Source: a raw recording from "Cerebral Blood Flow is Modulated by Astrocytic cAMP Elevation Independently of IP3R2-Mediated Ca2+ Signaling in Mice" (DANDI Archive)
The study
Astrocytes wrap the brain's blood vessels. The authors ask whether a rise in astrocyte cAMP changes vessel diameter, and whether that needs calcium release through the IP3 receptor type 2. In some mice, cortical astrocytes carry bPAC, a bacterial enzyme that makes cAMP under blue light.

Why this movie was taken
It is one of many recordings and belongs to the control group compared with bPAC mice. Male C57BL/6j mouse, 11 weeks, ketamine-xylazine anaesthesia; somatosensory cortex from above, one-photon macroscope. Astrocytes express Pink Flamindo, which brightens as cAMP rises. Vessels are dark; single cells are not resolved. Left: fluorescence, fixed contrast. Right: smoothed change from the first 18 s (mid-grey none, white brighter, black dimmer; black to white is -12% to +12%). Blue light is on from 18.9 to 21.9 s; the even flash then is light leaking into the camera. The clip is an excerpt of 150 frames, 0 to 119.2 s, 0.8 s apart, each averaging 4 raw frames. Blood volume, movement and bleaching also change brightness; motion and bleaching are not corrected. Spatial scale not recorded.

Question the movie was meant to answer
In a control mouse, does brightness over the cortex or its vessels change after the blue-light pulse, and if so, when and where?

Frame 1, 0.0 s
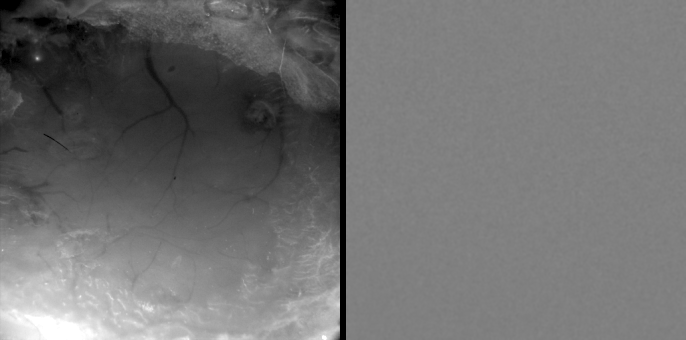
Astrocytes in this anaesthetised mouse's somatosensory cortex fill the tissue between vessels and press their endfeet against vessel walls, where they can influence the smooth muscle and pericytes that set diameter. Their cAMP normally reflects a balance: G-protein-coupled receptors, notably those for noradrenaline, drive adenylyl cyclases, while phosphodiesterases break cAMP down. Pink Flamindo reports that pool, here summed over many astrocytes. Surface vessels appear as a dark trunk dividing into finer branches because haemoglobin absorbs light; this view alone does not establish which are arteries or veins.

As a control, this mouse should lack bPAC, so the coming blue pulse should have no light-driven cyclase to activate. The experiment therefore asks what light, anaesthesia and spontaneous vascular activity do on their own. Any later change could come from native cAMP signalling, but also from blood volume, since a dilating vessel absorbs more light and dims the sensor without any fall in cAMP.

For now the cortex is at rest. The change map is almost uniformly mid-grey, with no vessel-shaped pattern, so neither astrocyte cAMP nor blood volume departs detectably from baseline. This frame belongs to that baseline, and the uneven raw brightness across the window cannot be read as differences in cAMP.

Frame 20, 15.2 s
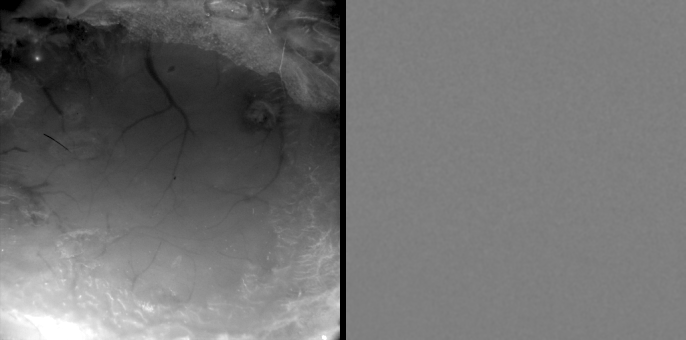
The cortex stays at rest through these 15 s: neither astrocyte cAMP nor local blood volume shifts detectably. The change map remains near mid-grey, with only fine grain that differs from moment to moment, and neither the trunk nor its branches emerge as dark or bright lines. Slow vasomotion, which in other mouse studies cycles at around 0.1 Hz, would have had time for at least one swing, so any such oscillation here is too small for this map to show. The lack of paired bright and dark vessel edges also argues against appreciable brain movement.

The quiet probably owes something to the anaesthesia. Xylazine activates alpha-2 receptors and is known to suppress locus coeruleus firing, which would limit the noradrenaline surges that can raise astrocyte cAMP. Because these frames help define the baseline, their average must sit near zero, but a transient or steady drift within them could still have appeared. The blue light has not yet come on.

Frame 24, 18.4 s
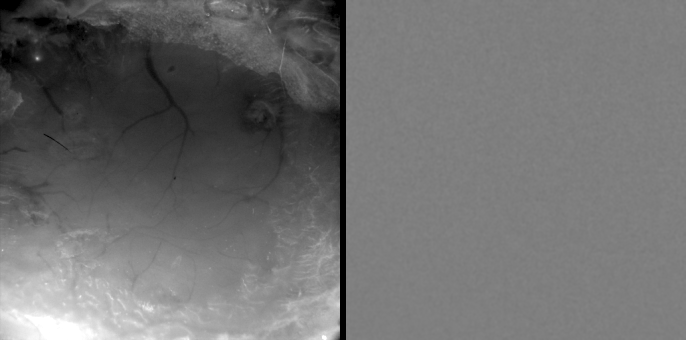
The cortex reaches the light pulse still at rest, with no sizeable shift in astrocyte cAMP or blood volume over these 3 s. The change map stays near mid-grey, its grain reshuffles from moment to moment, and neither the trunk nor its branches stand out.

The last frame adds a little: it falls just after the 18 s reference window, so nothing forces it toward zero, and it sits only about 0.1% below the baseline. Averaged over the whole view, brightness has been slipping by roughly 0.01% per second since the recording began. That gentle slope, present before any blue light, could be bleaching or a slight fall in astrocyte cAMP; nothing here separates them. Either way it is small, so synthesis and breakdown of cAMP are probably close to balanced and vessel tone roughly steady. The flash has not yet appeared, so this is the state, including its slow downward drift, against which any response to blue light can be judged.

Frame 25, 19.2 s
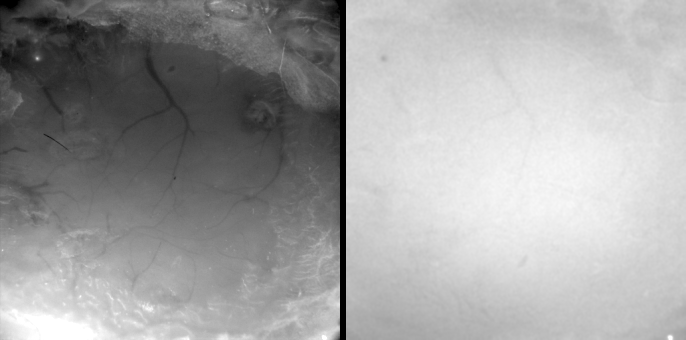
The cortex is now under blue light, but there is no evidence that its astrocytes have made cAMP. The change map jumps within one 0.8 s step, by about 10% over central cortex and 4 to 6% over most of the non-cortical margin around it, as expected from stray blue light reaching the camera. Astrocytes raising cAMP through native receptors would probably brighten Pink Flamindo over seconds and only where the sensor is expressed, and this mouse should lack bPAC.

The trunk and its main branches emerge as faint lines that brighten slightly less than their surroundings, by about 0.7 percentage points. Haemoglobin absorbs blue light strongly, so blood-filled vessels probably return less of it; dilation could also dim them, but smooth muscle rarely relaxes appreciably within a few tenths of a second, and the vessels look unchanged in width in the fluorescence view. While the light stays on, a few-percent change in cAMP or blood volume would be hard to separate from this leak.

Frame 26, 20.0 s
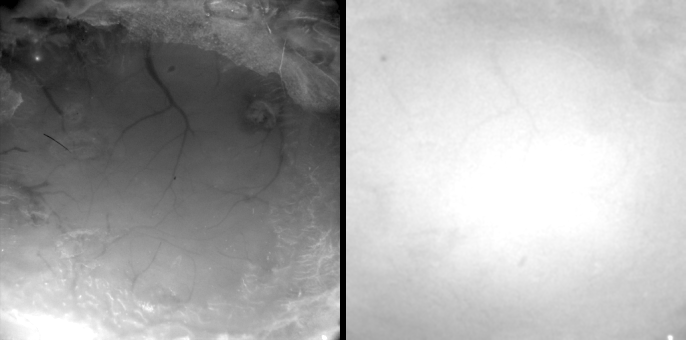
The cortex is still under blue light, and there is still no good evidence that its astrocytes are making cAMP. The signal rises further across the whole view, including the non-cortical margin, by about one point on average. Over central cortex it just passes the map's +12% limit, and the fluorescence itself puts the rise there near 12%. The rise looks like a stronger version of the previous pattern. Most simply, the light was on for only part of the earlier averaged frame and fills this one, with the beam probably strongest centrally.

A native cAMP rise could add to the central signal, because Pink Flamindo can respond within seconds, but the margin's brightening shows that much of the change does not need astrocytes. The trunk and upper branches still brighten less than nearby tissue, as absorbing blood would, and keep their apparent width in the fluorescence view. No dilation or constriction is detectable, though a small one could be hidden.

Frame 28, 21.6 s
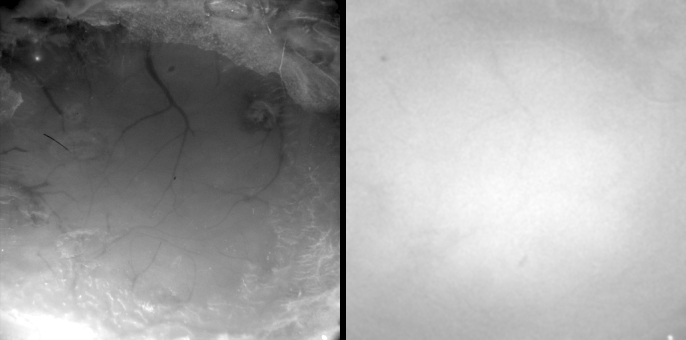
The cortex shows no separable cAMP or vascular response as the pulse nears its end. With the light fully on, the signal creeps up by a further 0.1 to 0.5 percentage points by 20.8 s, over central cortex and the margin alike. Continuing cAMP production could add such a creep in astrocytes, but the margin shares it, so a gradual effect of blue light on fluorescent material, or a slight change in the lamp, is simpler.

The signal then falls by about 1.5 points on average within one 0.8 s step, across both tissue and margin. Astrocyte phosphodiesterases would probably need seconds or longer to clear a cAMP rise, and they cannot dim the margin, so most of the fall is probably stray light ending partway through this averaged frame.

Absorption by additional blood could also dim the cortex, but it should follow the vessels or tissue supply. Instead, the trunk remains only a faint, less-brightened line, with no visible change in width in the fluorescence view. The remaining brightness still includes leak, so it cannot be read as a cAMP increase; a small or delayed response can be judged only once the light is fully off.

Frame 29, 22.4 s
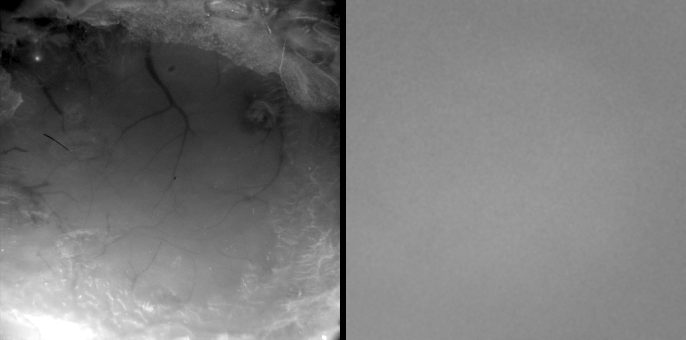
The cortex returns most of the way to its resting signal once the light ends, which argues against a large cAMP rise in its astrocytes during the pulse. A large amount of newly made cAMP would probably outlast the light, because phosphodiesterases and the sensor respond over seconds. Instead, most of the excess brightness disappears within one 0.8 s step, over cortex and margin alike.

A smooth excess remains: about 2% over central cortex and 1.6% along the brightest rim of the window, but only 0.3% over the non-cortical margin near the trunk. The light should have ended before this averaged frame, and the flash was stronger at that margin than along the rim, so leftover leak is a poor explanation. The pattern fits better a brief effect of blue light on strongly fluorescent material. Pink Flamindo is built from mApple (PMC5544736), and blue light raises the fluorescence of other mApple-based sensors without any change in their ligand (PMC13167472), although cells with Pink Flamindo alone brightened little under weak blue light (PMC5544736). A modest native cAMP rise is also possible, and its persistence will help separate these.

The vessels show no sign of responding: the trunk and branches no longer stand out in the change map and keep their apparent width.

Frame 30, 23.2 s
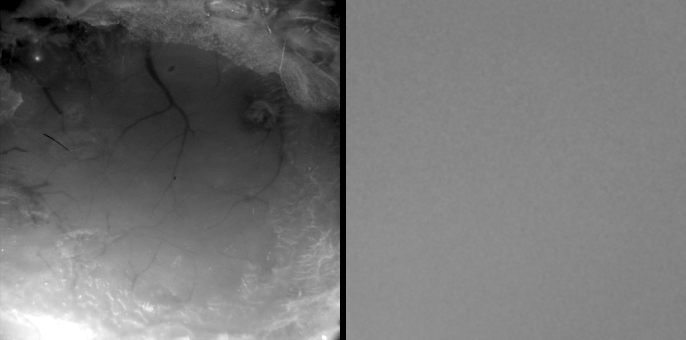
The cortex keeps settling toward rest. Over central cortex the excess left after the pulse more than halves within 0.8 s, from about 2% to 0.8%, without the trunk or branches appearing clearly in the change map. This weakens the case for a native cAMP rise there: astrocytes would have to degrade the cAMP and Pink Flamindo release it within about a second, probably too fast for both steps.

Along the brightest rim of the window the excess hardly fades, from 1.6 to 1.4%, so that rim is now the brightest part of the map. Two components therefore seem to be present: a short-lived one over central cortex and a slower one where raw fluorescence is highest. Both could be blue-light effects, on the sensor protein and on other fluorescent material. A longer-lasting cAMP rise confined to the rim cannot be excluded, but nothing marks it as astrocytic.

Added blood could dim the tissue too, but the vessels keep their apparent width and no clear dark vessel pattern forms. At just over 1 s after the light, however, a slower vascular or cAMP response could still be to come.

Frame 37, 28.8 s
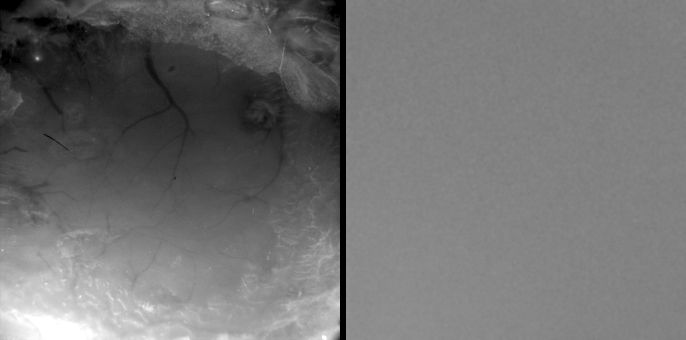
Central cortex settles almost to its resting signal, and by 7 s after the light neither a cAMP rise nor a vascular response has appeared there. Its excess fades to about 0.3%, mostly in the first second or two. Along the brightest rim of the window the excess persists at about 1.2%, fading only slowly. Astrocytes building up cAMP would have brightened Pink Flamindo over this period, so the trend runs the wrong way for a delayed rise anywhere in the view. The rim's slow component more probably reflects lasting light effects on strongly fluorescent material.

The vessels also had time to react. In mice without opsins, strong blue light relaxes arteriolar smooth muscle and dilates arterioles above an energy threshold, and it does so under ketamine-xylazine, the anaesthesia used here (PMC5290324). Here the trunk and branches keep their apparent width and leave no dark lines in the map. The pulse was therefore probably too mild to dilate them appreciably, or the vessels in view are veins, which did not dilate in that study. Small diameter changes would escape this view.

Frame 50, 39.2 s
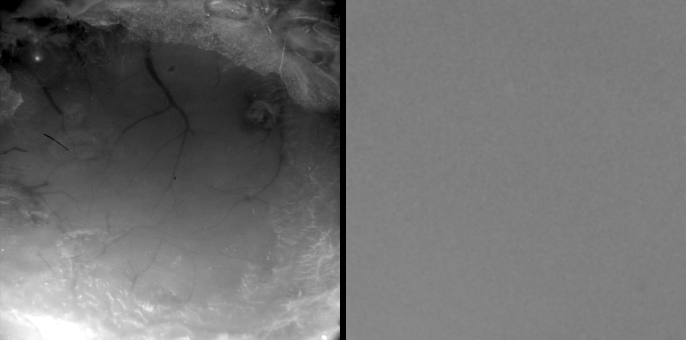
The cortex remains close to rest, and by about 17 s after the light neither a delayed cAMP rise nor a vascular response has appeared. Average brightness falls by about 0.4%, with a small ripple on the way and nearly half of the fall in a single 0.8 s step at the end. Central cortex is now slightly below baseline, while the brightest rim of the window keeps roughly half of its excess, about 0.6%. Astrocytes accumulating cAMP would have brightened Pink Flamindo instead.

The last step is nearly equal over cortex and non-cortical margin, which is too abrupt and too even for bleaching or for phosphodiesterases clearing cAMP; a slight change in illumination is more likely. The slower part could be bleaching, recovery of light-affected fluorescence, or a slightly falling cAMP level. A small increase in blood volume could also dim the tissue, but the trunk and branches keep their apparent width and leave no dark pattern in the map. Responses lagging the pulse by some 10 to 17 s are therefore absent at this sensitivity, as expected if these astrocytes lack a light-driven cyclase.

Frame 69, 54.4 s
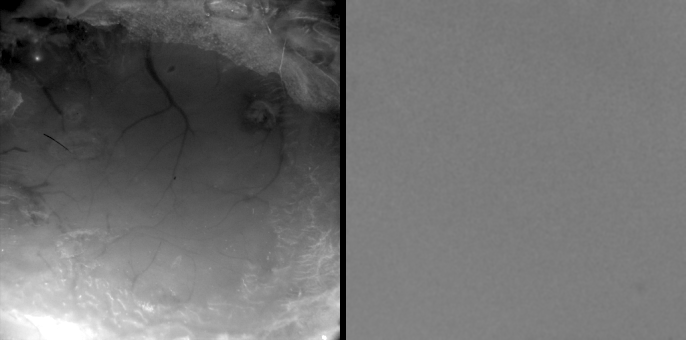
The cortex remains near rest, and by about 32 s after the light neither a delayed cAMP rise nor a vascular response has appeared. Average brightness slips by another 0.2%, nearly all of it by 45 s, and then holds level. Most of the map now lies about 0.3% below baseline, a little lower toward the trunk's wide end, while the brightest rim of the window is still about 0.2% above it.

Recovery of light-affected fluorescence alone should level off at baseline, so something else is also dimming the view, such as bleaching or a slight loss of illumination, since the fall is shared by the non-cortical margin. A small fall in astrocyte cAMP or a diffuse gain in blood volume remains possible, but the trunk and branches keep their apparent width and leave no dark pattern in the map.

In other work, bPAC keeps making cAMP after a blue flash with a time constant of about 10 s (PMC8522238), so cAMP made by it should have built up by now. Its absence here is consistent with astrocytes that lack the enzyme and whose native cyclases were not detectably engaged by the pulse.

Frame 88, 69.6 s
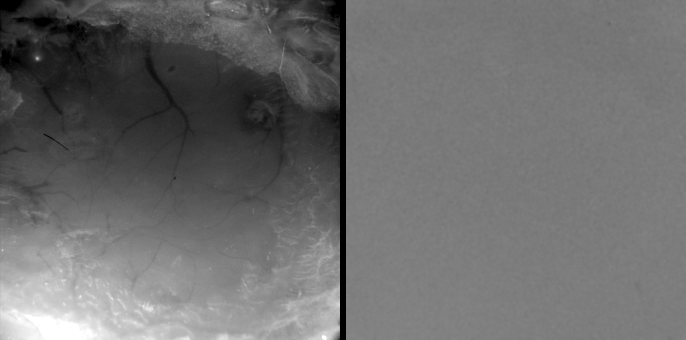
The cortex stays near rest, and by about 48 s after the light neither its astrocytes nor its vessels show a delayed response. Average brightness drifts down by only about 0.15%, with a shallow dip and partial return on the way, and nearly the whole map is now slightly below baseline. The change is diffuse and has no clear onset.

Going below baseline makes recovery of light-affected fluorescence insufficient on its own. The slope over this interval, about 0.01% per second, is close to the one already present in the 18 s before the pulse, so it need not be a response to blue light; slow bleaching of Pink Flamindo would fit. A small fall in astrocyte cAMP, or a diffuse gain in blood volume, would look similar. Dilation of the surface vessels is a poor explanation, because the trunk and branches keep their apparent width and leave no dark pattern in the map.

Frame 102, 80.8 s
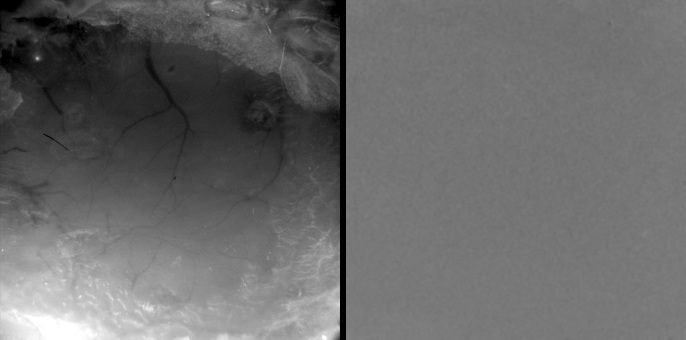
The cortex stays near rest, and by about 59 s after the light neither its astrocytes nor its vessels show a delayed response. Average brightness falls by almost half a percent, but not evenly: most of the fall comes in the last 4 to 5 s, and it leaves the whole map below baseline. Newly made cAMP would push Pink Flamindo the other way.

The quicker fall reaches cortex, bright rim and non-cortical margin together and by similar amounts, whereas a fall in astrocyte cAMP or a gain in cortical blood volume should contribute little outside the tissue. Bleaching would not speed up like this under steady light, so a shared change such as a small drop in illumination or focus is more probable, although light scattered from the cortex could carry some of its dimming outward. A small fall in cAMP could still be hidden beneath it.

The trunk and branches keep their apparent width and leave no dark pattern in the map, so vessel tone is probably steady at this sensitivity.

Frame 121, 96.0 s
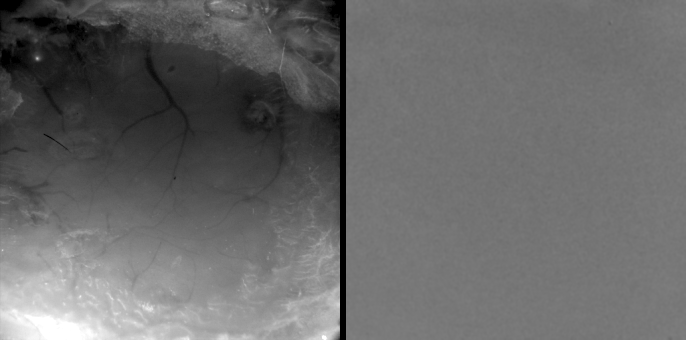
The cortex stays near rest: by about 74 s after the light, neither its astrocytes nor its vessels show a delayed response. The fall already under way ends by about 84 s, after which brightness holds nearly level at about 1.1% below baseline. A decline that stops like this is not simple bleaching. It was shared with the non-cortical margin, so it probably reflects illumination or another influence common to the view rather than falling astrocyte cAMP.

The added time matters because native astrocyte cAMP can be slow. In other mouse work with this sensor, noradrenergic fibres driven repeatedly raised astrocyte cAMP to a peak after about 33 s, and 30 s of stimulation brightened the sensor by about 15%, whereas 3 to 5 s did nothing significant (PMC6981284). A response of the larger kind should have been visible by now; one as weak as the smaller could be missed.

The trunk keeps its apparent width. Averaged over these 15 s, its upper part is about 0.1% brighter than the tissue beside it, a trace too faint to see in single frames and opposite to the darkening that dilation should give.

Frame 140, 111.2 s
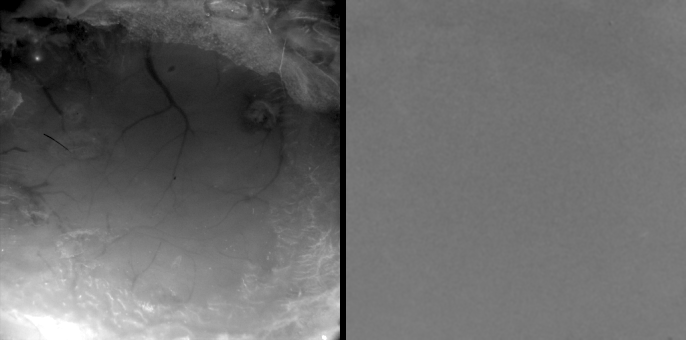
The cortex hardly changes over these 15 s. By about 89 s after the light, neither its astrocytes nor its vessels show a clear late response. The map stays about 1% below baseline, with a shallow return of 0.1 to 0.2% in the middle of the interval that the non-cortical margin partly shares. Bleaching cannot reverse, so part of the slow wandering has another cause, probably illumination; a small cAMP rise could hide within it but should not appear outside the cortex.

The upper trunk is now about 0.2% brighter than the tissue beside it, and fainter traces follow a neighbouring vessel. This is the opposite of the darkening expected from dilation. Mild constriction or less blood could produce it, but the trunk's apparent width is unchanged, and dark vessels may simply lose less brightness than the tissue as a whole. The simpler reading is that astrocyte cAMP and surface-vessel tone are both close to steady. Changes of a few tenths of a percent, or small changes in diameter, would still escape this view.

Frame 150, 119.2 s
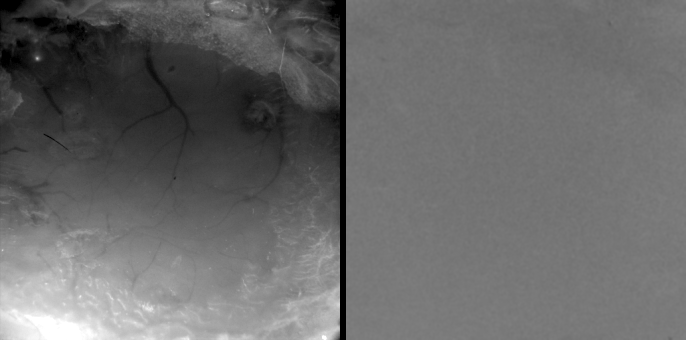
The cortex ends the clip near rest, and by about 97 s after the light its astrocytes show no late cAMP response. The map stays about 1% below baseline without a further clear trend, so Pink Flamindo gives no sign of newly made cAMP.

The vessels are less certain. Faint brighter traces, about 0.2%, persist along the upper trunk and a vessel beside it; single frames show them unevenly because they are close to the noise. Slightly less blood, from mild constriction, could produce them. So could uneven dimming, because a vessel holds little sensor of its own and may lose less of its light than the tissue around it. Sideways movement is a poor explanation, since any shift is tiny and the bright line lacks a dark partner on the other edge. Apparent width does not change, and the traces have no onset tied to the pulse.

Overall, the pulse gave a flash, a brief excess over central cortex and a slower one along the bright rim, but no sustained cAMP rise or dilation at this sensitivity. That is what a cortex without bPAC should do, though one control recording cannot settle it.

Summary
Cortical astrocytes set their cAMP by balancing receptor-driven synthesis against breakdown by phosphodiesterases, and their endfeet contact vessel walls, where they can influence diameter. Pink Flamindo reports this cAMP, while haemoglobin in the vessels absorbs light, so blood volume also affects brightness. Without bPAC, blue light should not drive cAMP synthesis.

From 0 to 18.4 s the cortex rested, apart from a drift of about -0.01% per second. From 19.2 to 21.6 s brightness rose across tissue and non-cortical margin, to about +12% centrally and 4 to 7% at most of the margin, mostly through light leak; blood-filled vessels brightened slightly less. At 22.4 s most of this vanished. An excess of about 2% over central cortex fell to 0.8% by 23.2 s and 0.3% by 28.8 s, while the brightest rim of the window kept 1.2% at 28.8 s and faded over tens of seconds. Brightness then wandered down unevenly: most of the view was below baseline by 39 s, a quicker fall at about 76 to 84 s was shared with the margin, and it then stayed near -1% with a slight rebound. Trunk width stayed constant, although a faint bright trace grew along the upper trunk to about 0.2% from 96 s.

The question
Brightness changes after the pulse, but no sustained response attributable to astrocyte cAMP or vessel dilation appears. The central excess lasts about 2 s; the slower one follows the brightest rim, not the vessels. Later dimming is shared with the margin and comes partly in steps, so illumination probably contributes as well as bleaching. The vessel traces are brighter, not darker, and have no onset tied to the pulse.

The movie answers well for large changes. In a bPAC mouse recorded the same way, a 3 s pulse left the cortex about 8% brighter just after the light and still over 6% brighter at 54 s, with the vessels as darker lines in the map; nothing like that happens here, nor in a second control mouse. It cannot exclude changes of a few tenths of a percent, small diameter changes, or responses hidden by the flash, and this study has no no-light comparison among the recordings checked.

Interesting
1. The signal stays up to 2% bright just after the pulse, then relaxes over central cortex within about 2 s but over tens of seconds at the bright rim. A 1 s pulse in the same mouse left a smaller excess, so it probably grows with light dose. Blue light may briefly alter Pink Flamindo, as it does other mApple-based sensors (PMC13167472), although cells with Pink Flamindo alone brightened little under weak blue light (PMC5544736); a small native cAMP rise is possible. Confidence in a light effect on fluorescence is moderate. Test: pulse a cAMP-insensitive mutant and sensor-free mice at several doses.

2. Faint bright traces follow the upper trunk and a neighbouring vessel late on, and are stronger in the same mouse's 1 s recording. Uneven dimming of tissue and vessel, or mild constriction, could cause them. Confidence in a vascular cause is low. Test: measure diameters at higher magnification and add reflectance imaging at a haemoglobin-isosbestic wavelength, with no-light controls.

3. No slow vessel oscillation or light-evoked dilation is detectable, although blue light can dilate arterioles of opsin-free mice under ketamine-xylazine (PMC5290324). The pulse may be below that threshold, or the vessels in view may be veins. Confidence in true quiescence is low because sensitivity is limited. Test: image arterioles with two-photon microscopy in awake and anaesthetised mice across blue-light doses.

